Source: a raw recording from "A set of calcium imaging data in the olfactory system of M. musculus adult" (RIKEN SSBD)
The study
Two-photon GCaMP imaging in living adult mice of sensory neurons, their axon terminals in glomeruli, and mitral/tufted cells. The collection compares activity during nasal airflow (natural breathing, artificial sniffing or continuous flow) and during odors at several dilutions.

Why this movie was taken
It is one trial of a guaiacol/acetophenone series with continuous or periodic airflow. Here the odor is guaiacol 1:1000 with continuous nasal airflow in place of sniff pulses; both are inferred from file labels, and the odor itself may be pulsed. The target is olfactory bulb mitral/tufted cells (dendrites in glomeruli, inferred); the GCaMP variant is not recorded. Both panels show the same 509 x 24 µm strip, 0.66 µm per pixel. Top: fluorescence (gray, fixed contrast). Bottom: dF/F against the mean of 47-52 s, blurred by 4 µm: black no change, red +30%, yellow +80%, white +150% or more, blue -25%, cyan -50%. The 207 frames, 0.106 s apart, each average 3 scans and cover 47.0-68.8 s of a 76 s recording. Stimulus times are not recorded; odor onset near 54 s is inferred from other trials. Motion, bleaching and detector offset are uncorrected, and the narrow strip shows little of any structure.

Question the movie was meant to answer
Does fluorescence in this strip change around the inferred odor time under continuous airflow, and if so where, when and in which direction?

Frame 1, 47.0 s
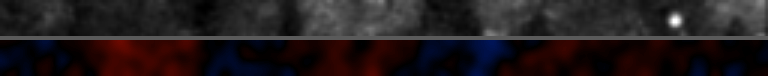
This strip probably crosses the glomerular layer of the olfactory bulb, where mitral and tufted cells spread their apical dendritic tufts. Each glomerulus collects axons from sensory neurons expressing one odorant receptor. Those axons release glutamate onto the tufts, and periglomerular and short-axon cells shape the response through inhibition. Calcium entering active dendrites brightens GCaMP, so fluorescence follows spiking and synaptic drive with a lag, while a drop suggests that ongoing activity has fallen, through inhibition or loss of drive. Rodent sensory neurons also respond to airflow pressure (reviewed in PMC12506969), and sniffing normally packages input into bursts. Continuous airflow should weaken that rhythm, so the trial asks how guaiacol changes the tufts without it.

The bulb is now in its pre-odor state, about 7 s before the inferred onset. Brighter neuropil patches tens of micrometres wide, separated by darker gaps, fit neighbouring glomeruli, although so thin a slice cannot outline them. One dim stretch about 75 µm wide, near glomerular size, averages only about 7% above its baseline mean, and a narrower zone sits slightly below. These may be spontaneous or airflow-driven fluctuations, but changes this small could also be noise in dim tissue. The compact bright body, about 10 µm across, is probably a soma and shows no clear change.

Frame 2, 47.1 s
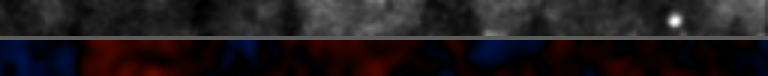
The bulb stays in its pre-odor state, with no clear change in activity over this single 0.1 s step. The glomerulus-sized dim stretch remains modestly above its baseline mean in a second independent frame, so scan noise alone is a less likely explanation. GCaMP's slow calcium unbinding would carry a raised signal from one frame to the next, but a small tissue shift could persist just as well.

The neuropil at the strip's far end, beyond that stretch, dips slightly below baseline. The dip is shallow and in dim tissue, where few photons make dF/F flicker, so it is not evidence of inhibition. The probable soma remains steady.

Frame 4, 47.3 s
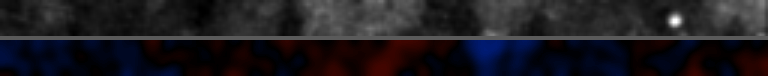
The bulb shows no organised response yet, as expected about 6.5 s before the inferred odor onset. The dim, glomerulus-sized stretch loses nearly all its elevation, going from about 5% to 1% above its mean in 0.1 s and staying there. Most GCaMP variants release calcium over a few hundred milliseconds, so a real dendritic transient would probably have left more of a tail. Noise in a low-photon region explains so small a change at least as well.

The smaller bright neuropil patch across the dark gap averages about 6% below its mean for two frames, slightly deeper toward the gap, while the larger patch opposite stays some 4% above its own. Sideways tissue movement is an unlikely cause, because the anatomy stays in register to about 0.1 µm. A brief lull in tuft activity fits, though a small focus shift cannot be excluded. The probable soma stays steady.

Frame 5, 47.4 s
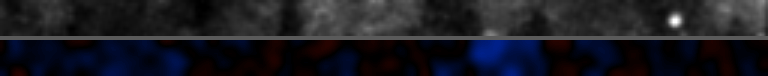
The smaller neuropil patch is now the only place where a low signal has held and spread. It averages about 8% below its mean and the dip covers most of the patch, about 45 µm, rather than mainly the gap-facing part. The larger patch opposite has returned to its mean.

A patch-wide low lasting about 0.3 s fits GCaMP kinetics and would make sense if the tufts of one glomerulus, which share sensory input, were briefly less active together. The tissue has not moved sideways, although a small focus shift could still dim one patch. It need not be inhibition: the reference is the mean of 47-52 s, so tufts that become more active later in that window would look low now.

The dim stretch stays slightly below its mean, and the probable soma is steady. None of this can be an odor effect if onset is near 54 s.

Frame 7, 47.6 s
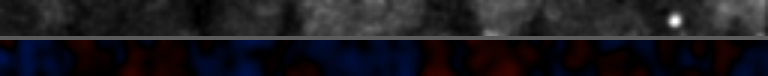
The tufts in the smaller neuropil patch leave their brief low state. Their signal recovers from about 8% below baseline to about 2% above it within 0.1 s, then holds near 3% for a second frame. Fast GCaMP variants can rise this quickly, so renewed firing in one glomerulus could explain the recovery, and the low may have been a short lull. It gives no sign of sustained inhibition.

Neuropil between that patch and the probable soma also rises by about 4% for a single frame. That is little more than its usual scatter, so it does not show that the whole region brightened together, and it does not weaken the idea of a lull in one glomerulus. The tissue stays in register to about 0.1 µm.

The larger patch dips about 3% and the dim stretch shows mixed, shallow changes, so the pre-odor bulb still shows no organised response.

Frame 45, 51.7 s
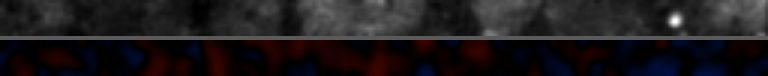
The bulb is still in its pre-odor state, and its tufts show no lasting change from about 4 s earlier. Because this frame falls inside the 47-52 s reference, values near zero are expected.

The fluctuations are organised by patch. The larger patch rose about 9% near 51.0 s, then fell to 5% below its mean at 51.3 s as the smaller patch rose 11%; the neuropil at the end beyond the dim stretch rose 8% at 51.5 s. Each change faded within a few frames. The two bright patches swing several times more than the dimmer neuropil on either side of the probable soma, and they do so while the tissue stays in register, so movement is an unlikely source. Tufts in separate glomeruli receiving their own spontaneous or airflow-driven input fit better.

No shared beat links the patches. In the companion trials with periodic airflow the same glomeruli swing together every 0.6 s, the larger patch by about 20% each way, so continuous flow has removed that sniff-locked drive. The probable soma stays steady. Any odor response must outlast or exceed this background.

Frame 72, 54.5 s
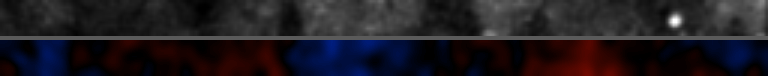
Separate glomeruli still change at different times, and none yet shows a clear odor response, although the inferred onset passed about half a second ago. Tufts in the larger patch fell to about 11% below baseline near 54.3 s and are still 6% low. The drop fills the patch almost to its borders, so a whole-strip focus shift is unlikely, but it is no deeper than the lull this patch showed near 52.3 s. Lateral inhibition through periglomerular or short-axon cells could silence ongoing firing in this way; an ordinary lull explains it equally well.

The smaller patch stayed 4-11% low from about 53.5 s and recovered by 54.4 s. That is longer than its earlier lulls but no deeper than the background, and it began before the inferred onset, so it is unlikely to be suppression by guaiacol. Neuropil between it and the probable soma has just brightened by about 6%, only in this frame and barely beyond its earlier range. The soma stays steady. Persistence will decide whether either change is a response.

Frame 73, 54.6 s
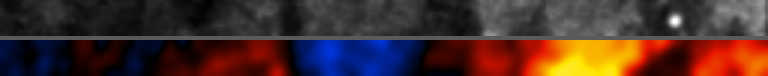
Guaiacol has probably begun to drive the bulb: tufts between the smaller patch and the probable soma are now strongly excited. Their signal jumps from about 6% to an average of 66% above baseline within 0.1 s, with parts near 90%, across some 75 µm, close to one glomerulus. This far exceeds the earlier fluctuations, so the slight brightening just before may have been its leading edge. Synchronous sensory input, amplified by external tufted cells and dendritic glutamate release, could recruit sister cells this quickly.

The tufts beyond the soma, at that end of the strip, rise by about 36%, the smaller patch by about 19% and the neuropil between the dim stretch and the larger patch by some 13%, so several glomeruli are recruited together. Tufts in the larger patch instead deepen to about 14% below baseline, now past their earlier lulls. A repeat of this trial shows the same fall at the same step, without a preceding low, so it probably belongs to the odor response; inhibition and reduced sensory input could each cause it. The opposing directions, the steady soma and the unmoved anatomy argue against tissue movement, but persistence is still untested.

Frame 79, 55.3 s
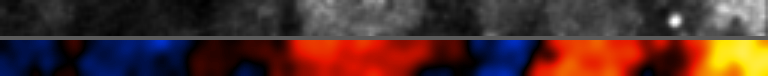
The odor-period response now unfolds as staggered excitation across glomeruli. Tufts next to the probable soma peak at 54.7 s, about 80% above baseline, fall to 7% by 55.2 s, then rise again to 35%. The far-end tufts beyond the soma peak later, at about 110% near 55.0 s, dip to some 50% and climb again to 80%. The larger patch bottoms out about 20% low at 54.7-54.8 s, then swings to roughly 40% above baseline by 55.2 s as those neighbours fade. The smaller patch has a real but single transient, 33% above baseline at 54.7 s, and is already 10% below its mean. The dim stretch drops to about 10% low by 55.1 s and stays there.

Sustained suppression in the larger patch is ruled out: its low phase was brief and gave way to excitation. Early inhibition followed by delayed drive or rebound could produce that sequence. The second rise comes about 0.6 s after the first, the interval of the artificial sniffs in the companion periodic-airflow trials, which makes timed odor pulses a good candidate. Two peaks cannot establish it. The steady soma and opposing changes argue against movement.

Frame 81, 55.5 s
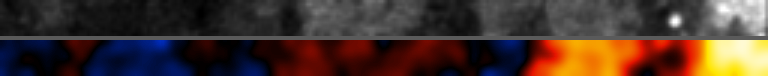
The odor-period excitation is building a second time at the soma end of the strip while the larger patch drops out of its own active phase. Tufts beside the probable soma climb from 35% to about 54% above baseline by 55.4 s, short of their first peak, then ease slightly. The far-end tufts reach about 113%, matching their first peak, and are still near it. Fresh glutamate release from sensory axons, amplified among sister tufted cells, could produce this recovery, so the input has not simply adapted away.

Tufts in the larger patch fall from 27% to about 9% above baseline, mostly in one 0.1 s step, quick even for a fast GCaMP. They again oppose their neighbours, which strengthens the idea of glomeruli active at different phases. Reciprocal inhibition or differently timed sensory input could each explain that, and a rhythm still rests on two cycles.

The smaller patch, strongly recruited by the first volley, is not excited by this one and stays slightly below its mean. The dim stretch remains about 7% low, several times more lasting than its earlier dips, through inhibition or loss of drive. The soma remains steady.

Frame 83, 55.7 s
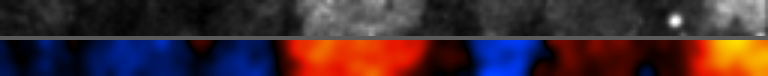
The glomeruli trade places again, which strengthens the case for a repeating sequence with each glomerulus active at its own phase. Tufts beside the probable soma fall from about 50% to 9% above baseline in 0.2 s, while the larger patch climbs steadily from about 9% to 37%, filling itself to its borders. It is again high about 0.5-0.6 s after its last peak, close to the interval in the neighbouring tufts. The far-end tufts fade a step later, to roughly 60%, keeping their lag.

Two rounds in matching order make chance fluctuation less likely. Pulsed odor is the likelier pacemaker: the interval is that of the artificial sniffs in the periodic-airflow trials, and no such beat was present before odor, as breathing alone might have produced. Mitral and tufted cells elsewhere follow odor pulses at this pace and faster (PMC9145232). Receptor-specific input and local inhibition could set each phase. The falls need a fast GCaMP, but the steady soma and opposing directions still argue against movement.

The smaller patch sinks to about 19% below baseline, beyond its pre-odor lulls of about 11%, as the larger patch rises. Lateral inhibition between them is possible, but loss of sensory drive between pulses would give the same timing.

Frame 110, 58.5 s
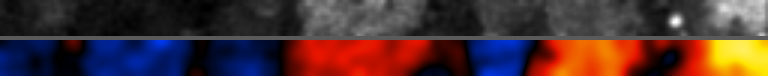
Guaiacol-period activity has settled into a sustained rhythm, with excited glomeruli keeping their opposed phases about 4 s after the first response. Tufts beside the probable soma fall to 9% above baseline at 58.1 s, climb to about 62% at 58.4 s, then ease. The far-end tufts bottom out in the same frame and return to about 95%, so their earlier lag has shrunk to well under a frame. The larger patch does the reverse, about 43% at 58.1 s and 16% at 58.4 s, roughly half a cycle away. The cycle is a steady 0.6 s, about 1.7 Hz. That regularity, its absence before odor and its match to the artificial sniff interval of the companion trials point to pulsed odor delivery rather than breathing, though odor timing is not recorded here.

The far-end peaks have shrunk from about 113% to 95% over these cycles while the tufts beside the soma peak as high as before, so adaptation differs between glomeruli.

The smaller patch stays about 12-22% low throughout the cycle and is lowest as the larger patch peaks. Tonic inhibition is one possibility, but glutamate imaging found that suppressed mitral and tufted cells had nearly always lost excitatory input too (PMC8059884). The dim stretch is still about 10% low; it fell within a few frames of the first volley, too abruptly for bleaching. The soma is steady.

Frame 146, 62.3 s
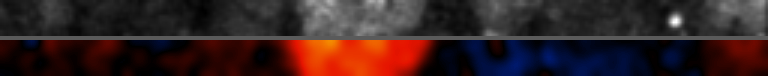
The bulb has left its rhythmic guaiacol state, probably because odor delivery ended. The last volley peaked at about 60.2 s, the tenth since 54.7 s, and the swings were gone by 60.6 s. Adaptation is an unlikely cause, because the final peak beside the probable soma was as tall as any after the first. Those tufts then sat 2-6% below baseline, and the far-end tufts dropped to about 12% and have eased to 8%. A rhythm that starts and stops with the response supports odor pulses over breathing as its pace.

Tufts in the larger patch instead become continuously active at about 40-49% above baseline, the level of their odor-period peaks but without the troughs, easing slightly by 62.3 s. They had risen in the gaps between volleys, so the sustained rise looks like the same after-pulse excitation with no further pulse to interrupt it. Repeat guaiacol trials show the rise at odor end too. Release from inhibition, an off-response or lingering odor could each produce it.

The smaller patch was lowest just after the last volley, about 25% down at 61.0 s, when the neighbours were already quiet, and has recovered to about 5% low. The dim stretch has returned near baseline and the neuropil between it and the larger patch has moved slightly above, so bleaching does not explain their earlier drop; reduced activity during the odor period does.

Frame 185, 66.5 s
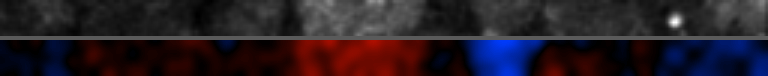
The bulb is moving back toward its pre-odor state, at a different pace in each glomerulus. Tufts in the larger patch keep an after-response, but it has fallen from about 40% to 15% above baseline over 4 s. Calcium here has changed within 0.1-0.2 s, so this slow fall probably reflects waning firing, perhaps as lingering odor or an off-response fades, rather than GCaMP decay. The 0.6 s swings have not resumed.

The far-end tufts, among the most strongly excited during guaiacol, have slid smoothly from about 8% above to 7% below baseline, perhaps through after-inhibition or reduced input. Uniform bleaching is unlikely because tufts beside the probable soma have returned to slightly above baseline.

Tufts in the smaller patch drop from near baseline to about 17% below within 0.5 s, while the larger patch is weakening. That counts against the larger patch's activity setting their suppression. Another inhibitory source or a lull like those before odor could explain it. The soma stays steady.

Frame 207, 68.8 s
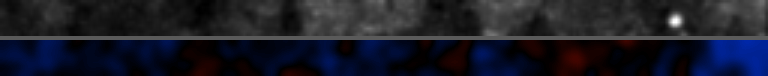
The larger patch's tufts have finished their after-response, falling from about 15% above baseline at 66.5 s to slightly below it now. This fits waning drive after guaiacol. Far-end tufts, strongly excited earlier, keep sinking to about 12% below baseline. A repeat guaiacol trial shows the same slow fall, whereas an acetophenone trial does not, so after-suppression or reduced sensory input is likelier than focus drift.

The smaller patch fluctuates irregularly: its tufts rise to about 14% above baseline at 67.6 s, fall to 12% below at 68.0 s, go from 5% above at 68.2 s to 16% below at 68.5 s, recover by 68.7 s, then dip slightly. The neuropil between the dim stretch and the larger patch rises to about 10% at 68.4 s and falls back, against a whole-strip shift. The drop at 66.5 s was therefore probably one of these background lulls rather than lasting inhibition.

These swings are about half a second apart, near the odor-period interval, but they are uneven, confined to one patch and not shared by the tufts that cycled during odor. They give no evidence that the guaiacol rhythm continues in the background. The soma stays steady.

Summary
Mitral and tufted cells spread dendritic tufts in glomeruli, where receptor-specific sensory axons excite them and local interneurons inhibit them. GCaMP reports the resulting calcium. The strip probably crosses several glomeruli. From 47 to 54 s their tufts showed only brief fluctuations, about 10% at most and largest in the two bright patches, with no shared rhythm. At 54.6-54.7 s tufts beside the probable soma jumped to about 80% above baseline, far-end tufts beyond the soma reached about 110% by 55.0 s, the smaller patch rose about 33% once, and the larger patch dipped about 20%. The larger patch then became excited too, and for ten cycles of 0.6 s, until about 60.5 s, it ran roughly half a cycle out of phase with the soma-side tufts. Far-end peaks shrank from about 113% to 82%, while those beside the soma held at 55-63%. The smaller patch and the dim stretch stayed about 16% and 9% low. When the cycling stopped, the larger patch stayed continuously active at 40-49%, strongest at about 61-63 s, and returned to baseline by about 68 s. Far-end tufts ended about 11% below baseline.

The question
Yes, fluorescence changes near the inferred odor time, and in both directions. The movie answers where, when and which way clearly. It only partly answers whether guaiacol caused it, because stimulus times are unrecorded and no blank was examined, but a repeat of the trial gives nearly the same responses in every patch, and acetophenone gives a different glomerular pattern. The frames at 47.0 and 47.6 s show the weak background. At 54.6 s, excitation beside the soma and at the far end coincides with a low larger patch. At 58.5 s, three patches are excited while the smaller patch and dim stretch are low. By 68.8 s most excitation has gone. Opposing directions, a steady soma and anatomy that stays in register within about 0.3 µm make movement an unlikely cause, and the late far-end low recurs in the repeat, which argues against focus drift.

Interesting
1. Glomeruli cycle in opposed phases despite continuous airflow. The cycle is absent before and after the response and has the 0.6 s interval of the artificial sniffs in the periodic-airflow trials, where the same glomeruli swing together even before odor. Pulsed odor delivery is therefore the likely pacemaker, with breathing or central drive less likely. I am confident of the rhythm and fairly confident of its source. Recording odor concentration and respiration alongside imaging, and changing the pulse interval, would settle it.

2. The larger patch changes from rhythmic to sustained activity near 60.5 s, then fades over several seconds. It had been rising between volleys, so odor ending may simply remove the interruptions; lingering odor could also keep driving it. The switch is clear and recurs in other guaiacol trials, periodic airflow included, but the mechanism is a guess. Varying odor duration, with sensory-axon imaging and local GABA-receptor block, would test it.

3. The larger patch dips before it is excited, and the smaller patch answers the first volley, then stays low. Lateral inhibition is plausible, but reduced sensory drive could lower either; in glutamate imaging, suppressed mitral and tufted calcium nearly always came with suppressed excitatory input (PMC8059884), and strong lateral inhibition came from only about 5% of surrounding sites (PMC6367436). I am fairly sure the changes are neural, since both recur in the repeat. Blank trials, imaging axons and tufts together, and silencing periglomerular or short-axon cells would test this.

